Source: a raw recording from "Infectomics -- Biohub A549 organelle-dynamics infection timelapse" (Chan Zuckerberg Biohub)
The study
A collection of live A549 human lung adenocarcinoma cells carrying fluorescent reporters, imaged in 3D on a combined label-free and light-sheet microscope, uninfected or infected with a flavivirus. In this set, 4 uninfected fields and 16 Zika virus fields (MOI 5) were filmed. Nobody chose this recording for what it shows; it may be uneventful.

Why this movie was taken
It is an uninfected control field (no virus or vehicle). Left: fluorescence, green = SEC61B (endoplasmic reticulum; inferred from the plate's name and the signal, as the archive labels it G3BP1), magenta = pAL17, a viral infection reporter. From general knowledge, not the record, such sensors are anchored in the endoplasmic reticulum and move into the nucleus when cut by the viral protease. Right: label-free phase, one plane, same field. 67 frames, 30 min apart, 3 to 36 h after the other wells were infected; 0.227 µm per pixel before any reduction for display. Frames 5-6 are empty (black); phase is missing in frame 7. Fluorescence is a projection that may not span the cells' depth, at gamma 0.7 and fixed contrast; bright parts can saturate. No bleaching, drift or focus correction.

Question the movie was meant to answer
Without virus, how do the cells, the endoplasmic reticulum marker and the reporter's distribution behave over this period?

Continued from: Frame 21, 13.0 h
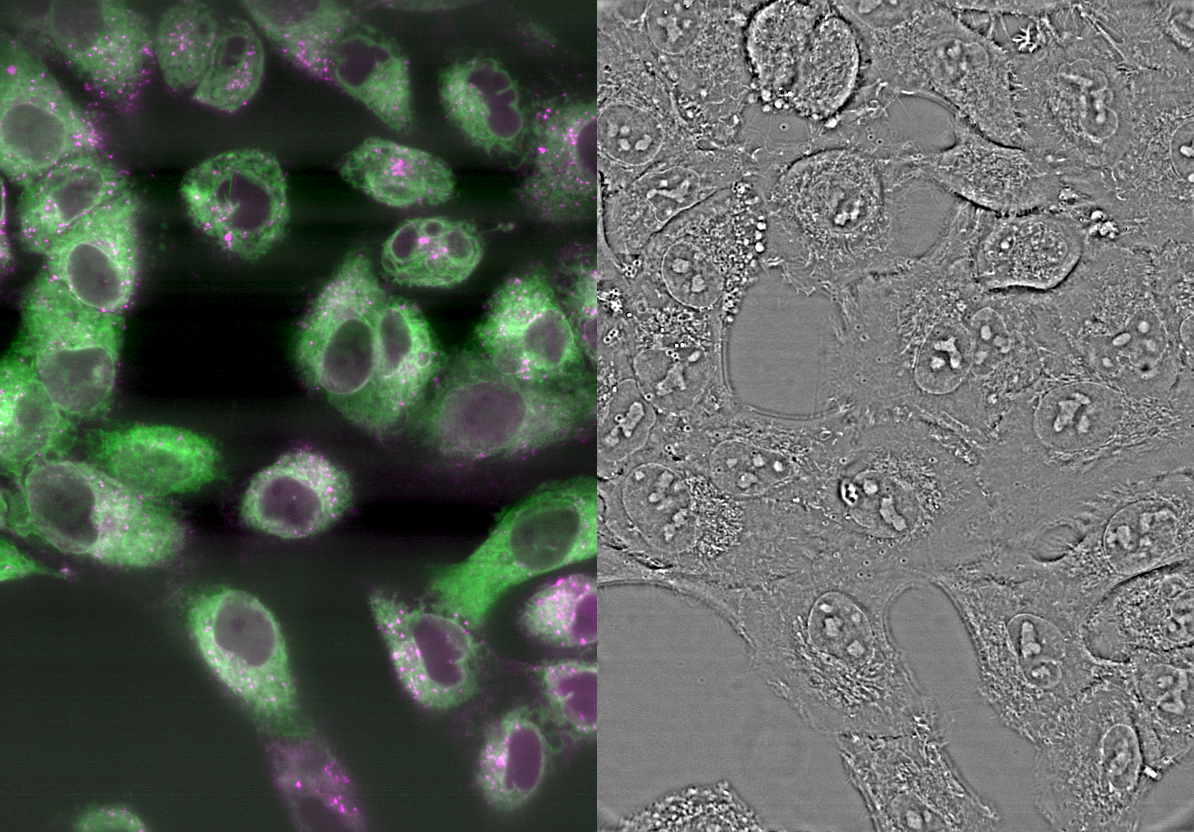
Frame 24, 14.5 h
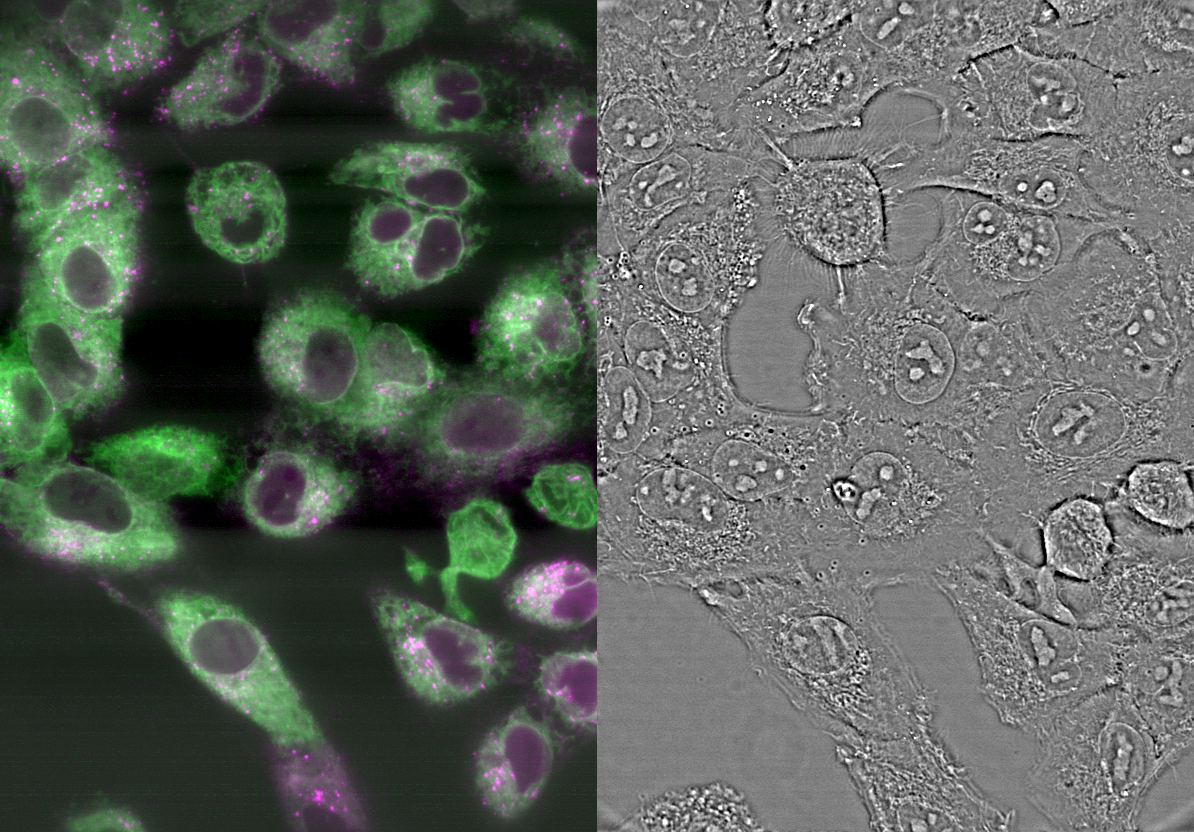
Division continues: one cell completes mitosis and the notched cell begins it. The strongly SEC61B-expressing cell bordering the lobed-nucleus cluster, one of two such bright cells here, is in interphase at 13.5 h. By 14.0 h it is round, with ER layered around a dark clearing and reporter puncta bunched at one side. By 14.5 h it has become two compact daughters, one still drawing membrane-filled tails from its former footprint, so late retraction does not block division.

The notched nucleus keeps its deep SEC61B-positive infoldings through 14.0 h as its nucleoli fade in phase. At 14.5 h the cell is round on retraction fibres, and ER surrounds a horseshoe-shaped clearing with a membrane-bearing centre. This is probably prometaphase, with chromosomes arranged around the spindle. Microtubule pulling may have helped fold the envelope beforehand.

Its neighbour's daughters have respread and refilled with reporter. The lower keeps two rounded nuclear compartments, each with nucleoli: perhaps connected lobes, or separate nuclei from imperfect segregation. The phase-dense body still sits at the edge of its cell's nucleus, without SEC61B signal.

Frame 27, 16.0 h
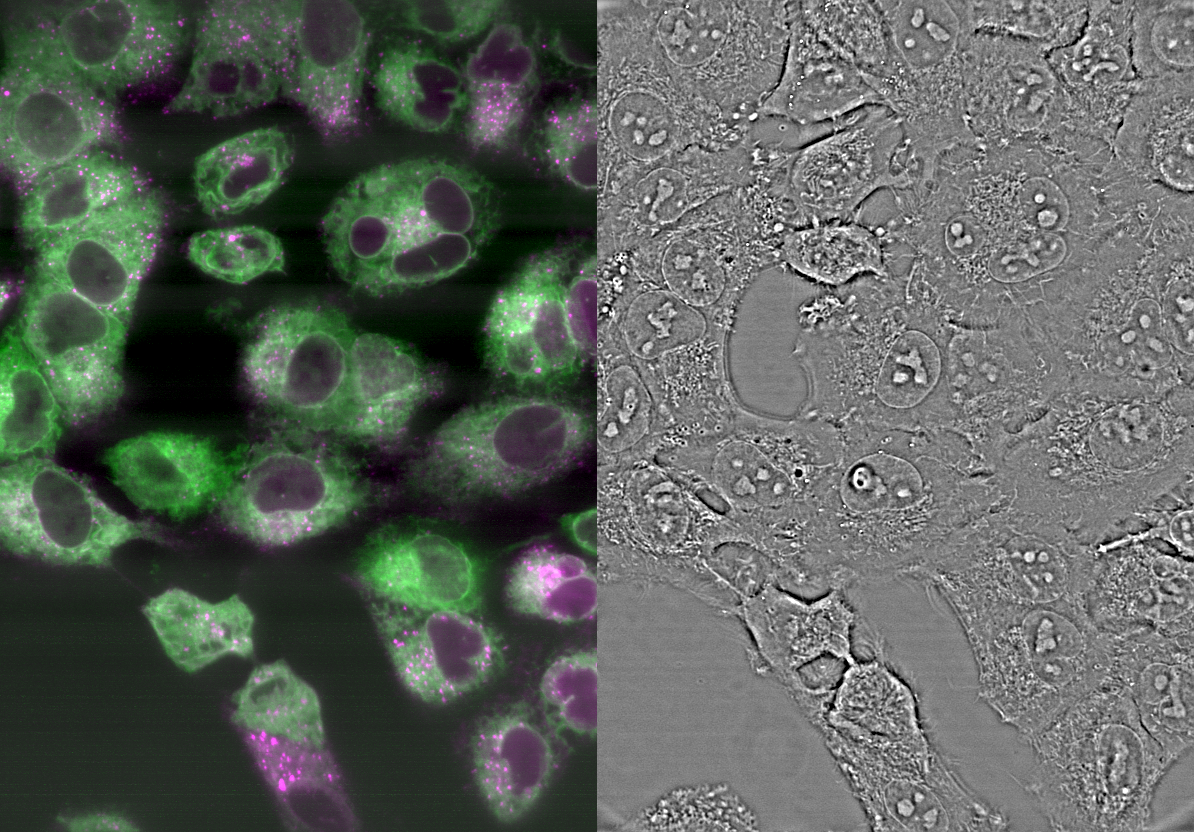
One division appears to be undone while two others complete. The daughters of the notched cell's neighbour, apart at 14.5 h, press together at 15.0 h and by 15.5 h share one continuous SEC61B-positive cytoplasm with no visible boundary. The cell now holds three reporter-filled nuclei around a central cluster of puncta, probably where their centrosomes and Golgi have met. The earlier "separate" daughters had therefore probably never finished abscission. Trapped chromatin can destabilise the bridge, and the lower daughter's two compartments, now apparently separate nuclei, make missegregation plausible; fusion of fully separated cells is less likely.

The notched cell stays round at 15.0 h and has split by 15.5 h, with vigorous blebbing around one daughter. By 16.0 h that daughter's nucleus has regained reporter, while its sister lags. The tapered cell by open substrate loses its nuclear reporter and smooth rim by 15.0 h, rounds by 15.5 h, and is two linked daughters at 16.0 h. Meanwhile, the strongly SEC61B-expressing daughter with tails has respread by 15.0 h, its nucleus rimmed again.

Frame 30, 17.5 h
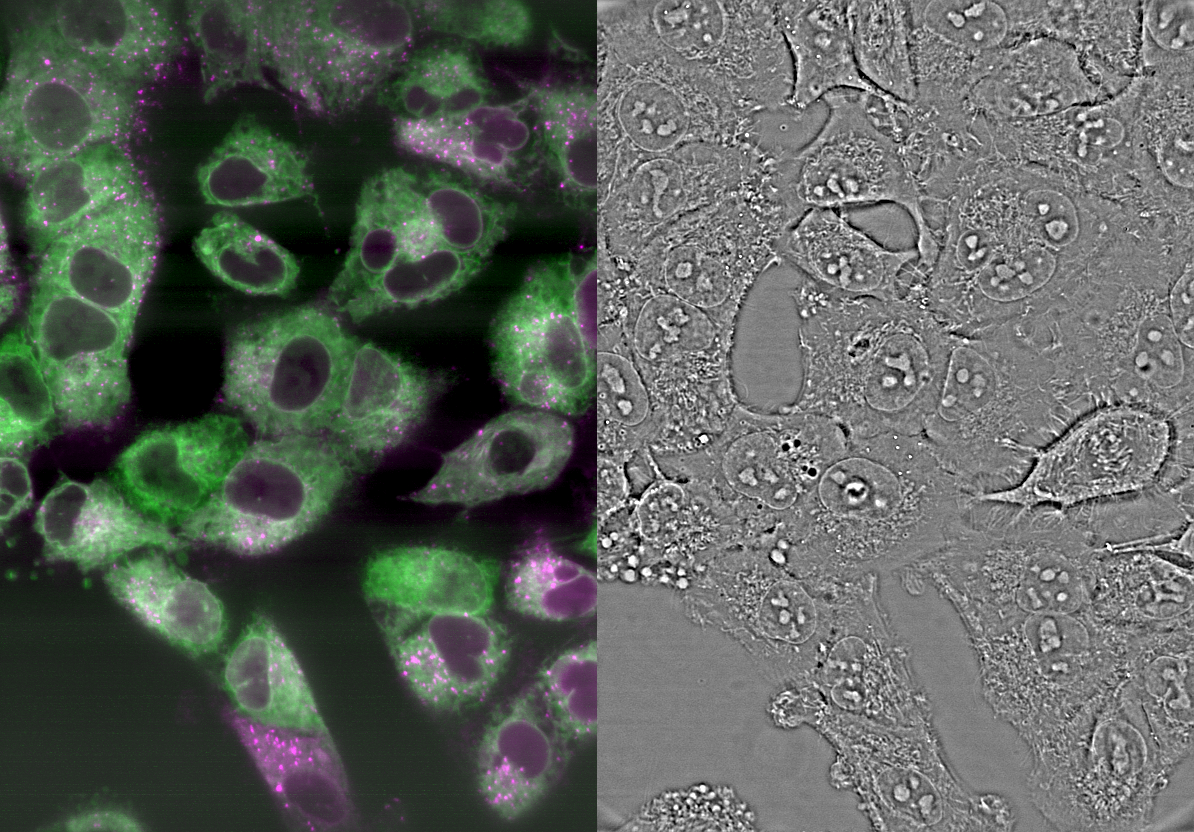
Cell division continues as the last round's daughters finish rebuilding their nuclei. At the left edge of the sheet, an interphase cell beside open substrate is round by 16.5 h, with SEC61B-bearing ER drawn into curved sheets. It leaves a few ER-containing fragments on its former footprint, perhaps torn from a retracting tail. By 17.0 h it is two compact daughters, and by 17.5 h the one lying within the field has respread with a rimmed nucleus.

On the right, a broad cell whose nucleus carried an SEC61B-positive fold at 16.0 h retracts by 17.0 h and loses its nuclear reporter. At 17.5 h it sits on retraction fibres, with rod-like, probably chromosomal, structures in phase. The fold echoes the notched cell's before its mitosis, though some interphase nuclei here fold too.

The notched cell's lagging daughter has regained nuclear reporter by 17.0 h, and both open-substrate daughters have re-formed nuclei with nucleoli. The three-nucleus cell remains undivided, supporting failed abscission.

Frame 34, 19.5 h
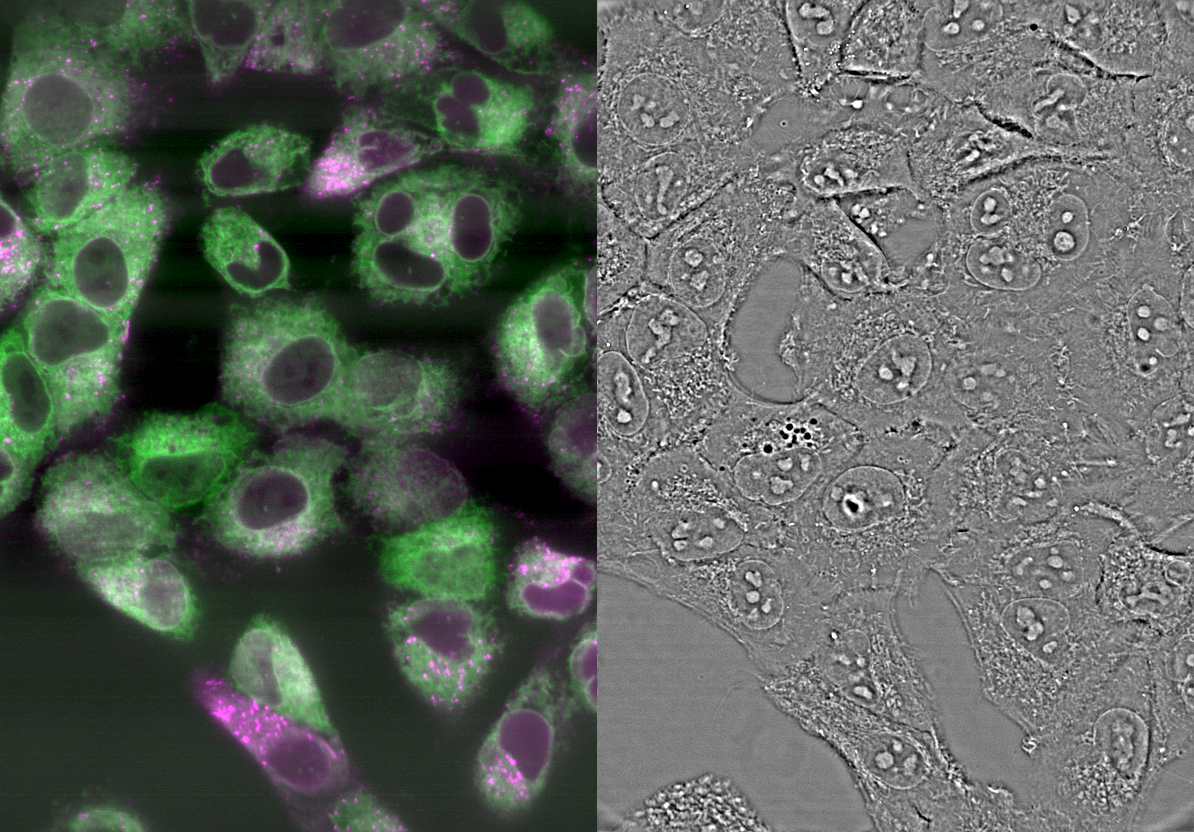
The last mitosis finishes and no new one begins. The broad right-hand cell, on retraction fibres at 17.5 h, is two separated daughters by 18.0 h, confirming the earlier reading. Both already have nuclei holding reporter at about half the cytoplasmic level, close to the mother's before division, so anaphase, cytokinesis and the return of import all fit within about 30 min. By 18.5 h they are so flat that their SEC61B looks faint, probably because less ER is stacked through their thickness. The left-edge daughter spreads too, its surrounding blebs gone by 18.5 h.

The three-nucleus cell stays whole. Its nuclei shift around a shared ER-rich centre, fitting one pooled microtubule-organising region. Below the probable pair of notched-cell daughters, the lower one keeps puncta at a nuclear notch, echoing its mother's organisation.

A reporter-rich upper cell becomes compact and tapered by 19.5 h, with puncta packed at one end but nuclear reporter retained, suggesting migratory polarisation rather than mitosis. In the other strongly SEC61B-expressing cell, left of centre and so far undivided, phase-dark vesicles become more numerous beside the nucleus. Their contrast is opposite to that of dense nucleoli, so watery vacuoles are likelier than lipid.

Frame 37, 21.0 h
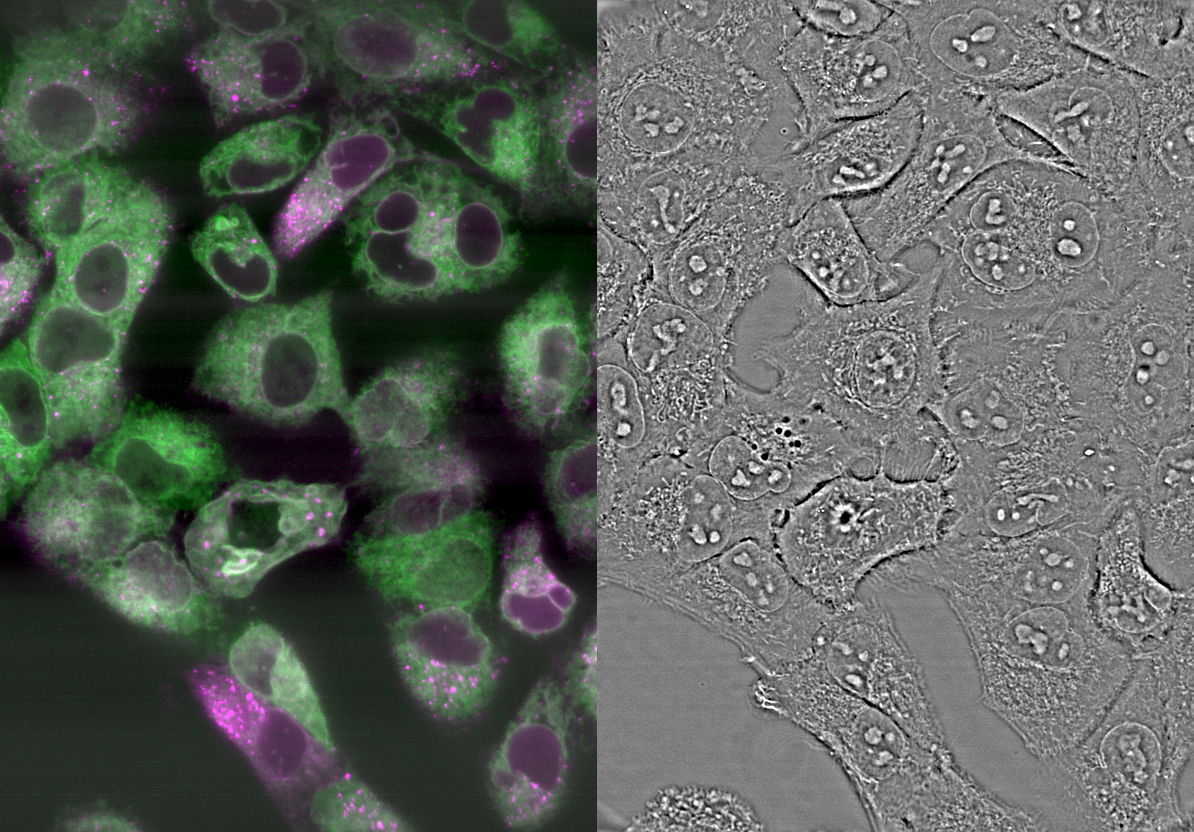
One cell has entered mitosis, caught this time at nuclear envelope breakdown. The cell beside the vacuole-bearing, strongly SEC61B-expressing one keeps a rimmed nucleus holding reporter through 20.0 h. By 20.5 h the smooth rim and nuclear reporter are gone and SEC61B-bearing strands cross the centre, although the cell is still spread. By 21.0 h its margins have retracted, its ER mesh has become thick sheets with a dense whorl beside a dark clearing, probably prometaphase, and its puncta are fewer and larger, perhaps clustered. The spiky figure at its centre in phase is the dense body that has ridden on this cell since the start, not chromosomes. Breakdown therefore precedes most of the retraction here.

The compact, reporter-rich cell lengthens and swings its punctate end around while keeping nucleoli and nuclear reporter, supporting polarisation over mitosis. Another reporter-rich cell, at the right and with a small second nucleus, pulls in its margins from 19.5 h; its nuclear rims and nucleoli persist, so this is loss of spreading rather than mitosis. Beside open substrate, a ruffle-like protrusion appears by 20.0 h and has collapsed to short fibres by 21.0 h, suggesting failed adhesion. The three-nucleus cell stays whole.

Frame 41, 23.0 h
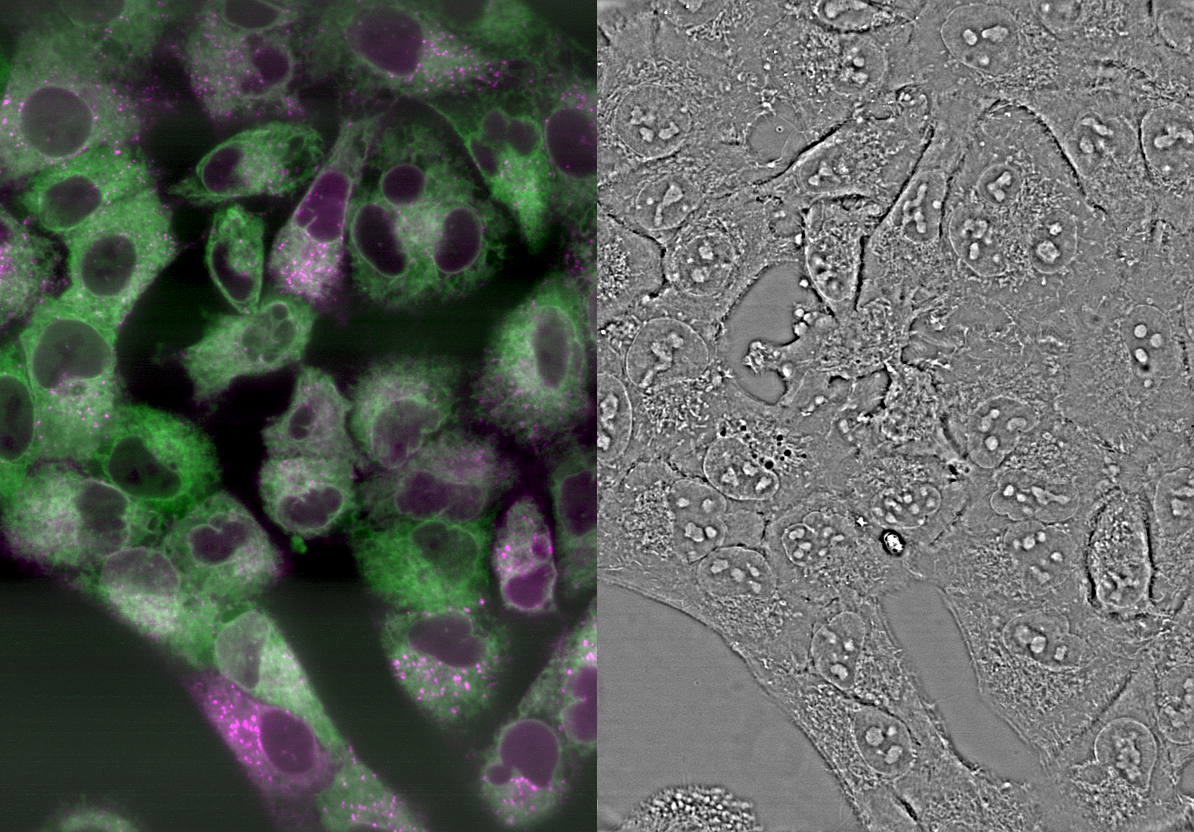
Mitosis passes from one cell to its neighbour. The cell in probable prometaphase at 21.0 h is two daughters by 21.5 h, the few large reporter puncta most obvious in the right-hand one. By 22.0 h both have rimmed nuclei holding reporter, and those puncta are no longer prominent, so the clustering was probably mitotic and reversible. The phase-dense body that rode on the mother is left between the daughters as they draw apart and again shows SEC61B signal from 22.0 h. It predates this division, so it is not a midbody remnant, and its regained signal argues against earlier digestion.

The central cell above still has a smooth-rimmed nucleus at 21.0 h. At 21.5 h SEC61B strands cross it while the cell is still angular, again placing envelope breakdown before full rounding. ER forms concentric layers around the spindle region at 22.0 h; at 22.5 h the cell pinches and blebs. By 23.0 h its daughters respread, the upper with several SEC61B-lined nuclear lobes or compartments, where overlying ER makes reporter hard to judge.

The three-nucleus cell stays whole around its shared ER-rich centre. The reporter-rich two-nucleus cell stays compact, its nuclei intact.

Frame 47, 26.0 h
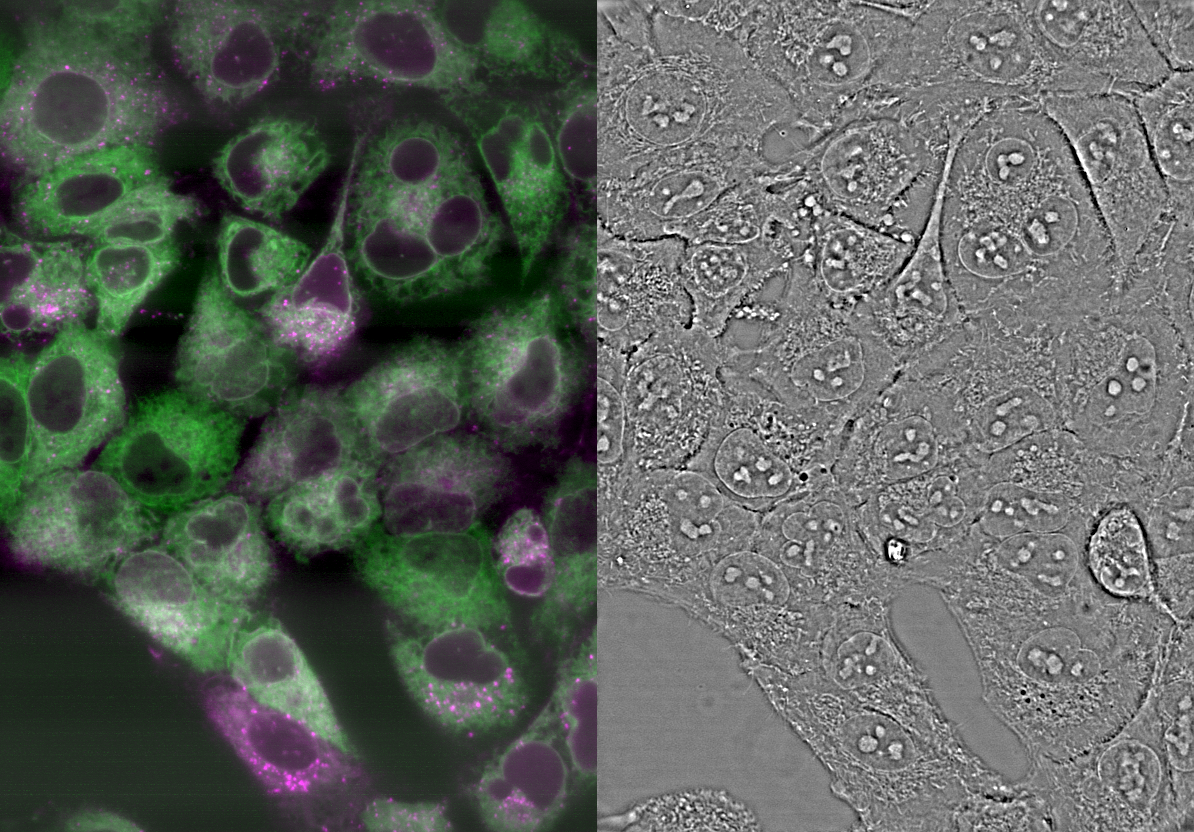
One more cell has gone through mitosis while the previous round's daughters reshape their nuclei. In the upper-left group, one cell is spread with a rimmed nucleus at 23.5 h. At 24.0 h it is angular, with SEC61B-bearing strands across its centre, so envelope breakdown again precedes rounding. By 24.5 h its ER rings a small clearing, probably around the spindle and chromosomes, and by 25.0 h it is two daughters. Both respread with rimmed nuclei by 26.0 h, holding at least as much reporter signal as their mother's weakly labelled nucleus, though overlapping ER adds to it.

The upper daughter of the central division resolves its lobes into one broad, creased nucleus by 24.0 h, so they were probably connected rather than separate nuclei. It looks poor in reporter beside the nuclei of neighbouring cells, but its signal is no lower than theirs; ER above or below it projects SEC61B over the nucleus, so true import cannot be judged. A daughter of the earlier, 21.5 h division instead becomes more deeply lobed, so smoothing varies.

The tapered, reporter-rich cell stretches its tail into a thread, puncta packed at the opposite end, consistent with migration. The three-nucleus cell remains undivided.

